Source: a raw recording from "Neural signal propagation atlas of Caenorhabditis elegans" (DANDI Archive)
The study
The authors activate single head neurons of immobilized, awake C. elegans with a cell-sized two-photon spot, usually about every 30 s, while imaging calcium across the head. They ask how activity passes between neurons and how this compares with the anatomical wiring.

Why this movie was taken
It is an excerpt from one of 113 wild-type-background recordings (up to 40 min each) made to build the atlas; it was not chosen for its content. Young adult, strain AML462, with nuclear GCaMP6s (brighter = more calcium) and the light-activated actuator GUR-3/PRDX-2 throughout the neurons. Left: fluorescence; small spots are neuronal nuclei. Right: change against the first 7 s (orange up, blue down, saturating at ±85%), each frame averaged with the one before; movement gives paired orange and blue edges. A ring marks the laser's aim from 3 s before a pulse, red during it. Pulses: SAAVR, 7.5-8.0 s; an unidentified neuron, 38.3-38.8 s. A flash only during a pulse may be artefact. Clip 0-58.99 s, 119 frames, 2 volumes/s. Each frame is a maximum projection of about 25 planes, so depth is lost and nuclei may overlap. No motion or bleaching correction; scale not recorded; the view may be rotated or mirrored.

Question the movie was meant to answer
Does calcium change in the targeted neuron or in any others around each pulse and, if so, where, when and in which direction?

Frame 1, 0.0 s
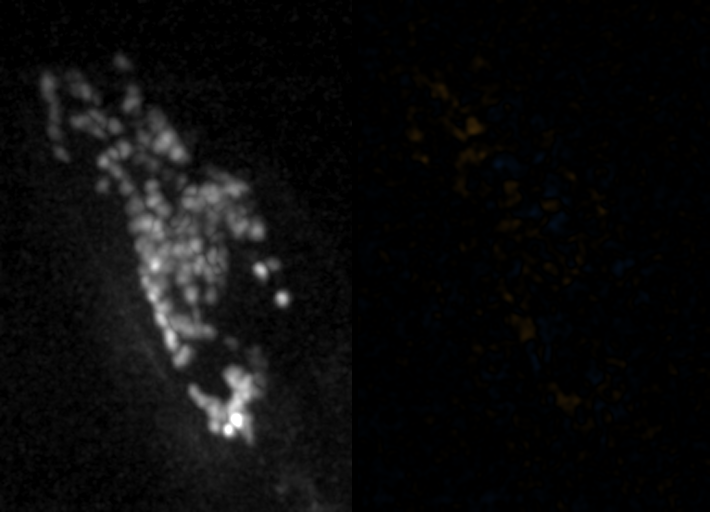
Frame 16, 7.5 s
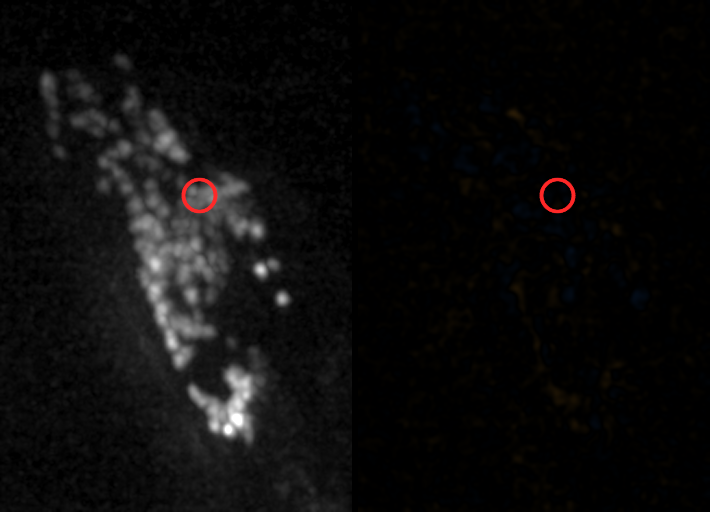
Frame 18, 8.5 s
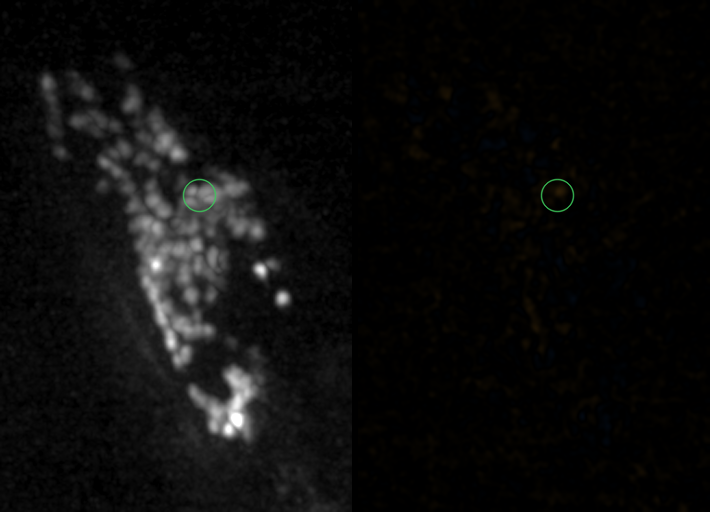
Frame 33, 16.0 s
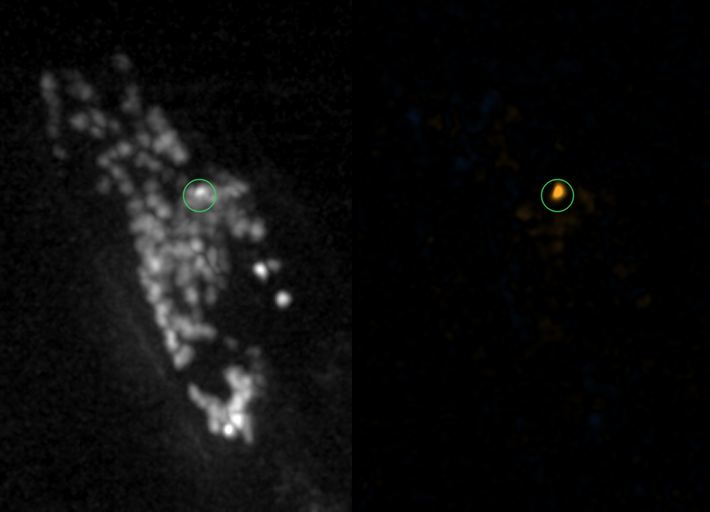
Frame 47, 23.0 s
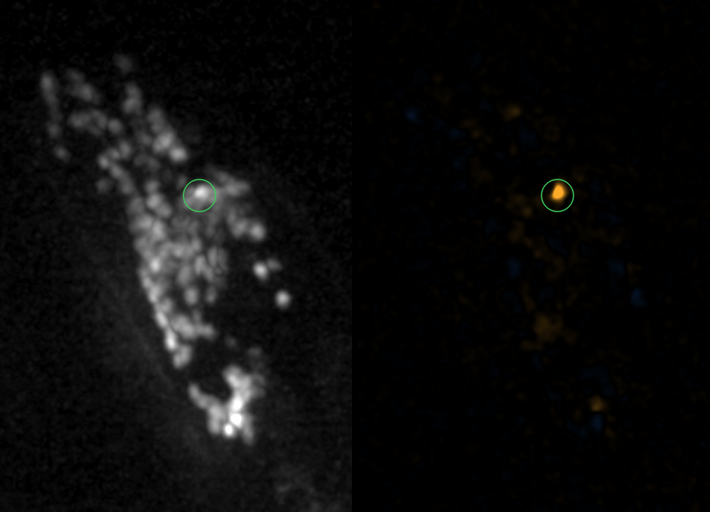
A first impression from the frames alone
Two-step response at SAAVR: a small immediate rise, a pause of several seconds, then a steep jump with the light long off. Seen: the aimed spot is slightly raised by 8.0-8.5 s, stays weak to 11.5 s (about 20% by the notes), then climbs steeply from 12 s and reaches the map's limit by 16 s, with no matching fall beside it. Known: GCaMP6s and nuclear calcium lag, but that lag should produce one smooth slow rise rather than a step, a shelf and a second rise. Inference: lingering GUR-3/PRDX-2 signalling may bring the cell to a threshold that opens voltage-gated calcium channels or releases internal stores, or partners may feed excitation back. Alternatively, the two steps belong to two nuclei stacked in depth, or the second is spontaneous.

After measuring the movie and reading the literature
Stimulated worm neuron brightens faintly, waits, then surges
A worm neuron hit by a half-second laser pulse brightened by about a fifth, held there for some three seconds, then tripled in brightness; late surges also followed nine of ten other pulses checked, but the small early step was clear only here, once, and its cause is untested.

The deciding tests could not be run: this is a maximum projection of one SAAVR pulse, with no single planes, repeats, actuator-free worms, dose series or mutants. What follows describes a trace; its mechanism is untested.

The trace is as the first reader described. The aimed spot steps up about 30% at 8.0 s, averages +19% and stays flat from 8.5 to 11.5 s, then climbs from 12 s to about +200%. It grows in place, drift is at most 0.2 px, and 0 of 59 other nuclei rise as much during the shelf.

The steep rise after the light is off is ordinary here. Of ten other pulses, in six worms including this one, nine gave a late rise larger than at every sham site, and eight of ten began at least 2.5 s after the pulse. RMDVL was weak, ADFL fast, AQR silent, and RID beat its best sham site only narrowly. A slow actuator response is a reasonable inference, since the strain's authors call second-messenger action proposed but unproven; they also liken GUR-3 rise times to odour responses, which does not favour an unusual lag. Wide variation in latency argues against one fixed delay.

The early shelf is the unusual part and the weaker one. Log-scale fits prefer an added step by 6-22 AICc units at the measured disc, less when it is moved 2 px left, but the linear fit is neutral. Among ten other pulses both log fits favour a step by more than 3 in only two, ADER and ADFL, and ADFL was already climbing. The early signal sits 1.5-1.7 px to the right of the late one, yet noise alone gives that distance 27% of the time; only the rightward direction, chosen afterwards, is rare. A neighbour is therefore neither shown nor excluded. Nor is lingering laser photophysics, although most targets' flashes fade within about a second.

The projection matters. SAAVR's spot is a dim gap between brighter nuclei, and in simulation a gradual rise hidden beneath others shows nothing for 1-4 s and then climbs steeply. It could have made part of the pause, though not by itself the immediate shelf. The excerpt also prevents comparison with other SAAVR pulses; the two-frame averaging affects only the right panel, which I did not measure.

A delayed response is thus supported by nine of ten pulses; a threshold is not tested. EGL-19-dependent all-or-none depolarisation in ASEL makes one possible only. The nearest paper, the source itself, describes variable autoresponses; what remains new is one shelf in one cell. The original GUR-3 paper could not be read.

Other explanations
Not exclusive; origins of the early step are 1-3.
1) Two-stage response within the cell (weak entry, then voltage-gated or store-driven calcium), 20-25%. For: flat shelf, log-F fits. Against: linear fit neutral; clear in 1 pulse, at best 2 of 11.
2) Early step from a neighbouring or overlapping nucleus, 30%. For: crowded projection, rightward offset. Against: offset distance is within noise, P = 0.27; early map correlates 0.79 with the late map.
3) Lingering laser photophysics, 20%. For: pulse-volume flashes at most targets (up to +1.29, RID). Against: most return near baseline within about 1 s, SAAVR's does not. No control.
4) Projection masking. In simulation a hidden gradual rise shows nothing for 1-4 s and then climbs steeply, so it can lengthen or create part of SAAVR's pause and steepness. It does not by itself create an immediate flat shelf; a shelf from one nucleus plus a masked rise in another remains possible.
5) Late rise spontaneous, about 3% for SAAVR: recurs in 9 of 10 other pulses, but sham sites nearly match for RID and unk28b, so nearby activity is not negligible there.
6) Network feedback, about 10%: no other nucleus exceeded 11% before 12 s; small inputs would be missed.
7) Drift, focus, bleaching: rejected.

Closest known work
PMC10632145 (opened in passages) is nearest: same recordings, variable autoresponses. Left as new: only the immediate shelf before the surge, clear in one pulse. PMC11228852 (TWISP, opened in passages): same strain; GUR-3 mechanism unknown; rise times likened to odour responses; no step-pause-step found. PMC9521893 (opened in passages): GUR-3/PRDX-2 light and H2O2 responses in native I2, compartment-dependent timing in PHA; different cells, GCaMP3, no single-cell pulse. PMC6401061 (opened in passages): all-or-none EGL-19-dependent depolarisation in ASEL; a precedent for a threshold, but voltage, another cell, no delay of seconds found. PMC4408612 (Bhatla and Horvitz 2015): tried, not in the open collection, unread; the most important gap.

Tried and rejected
Drift, bleaching, head-wide change: rejected. Peak-picking bias: sham sites, rejected for 9 of 10 late rises, only narrowly for RID. A two-step form in all targets: rejected; log-F step gain exceeds 3 in both fits for 2 of 10 others, about zero or negative in both for RMDL, RMDVL, AQR, unk14, unk84 and unk28b; unk28a and RID gain 6 in one fit only. This corrects my earlier reliance on linear fits alone. Neighbour offset as evidence: tested against noise and found inconclusive. Projection masking: simulated; can create a pause, not an immediate shelf. Ring overlay: unlikely, the disc lies inside the ring.

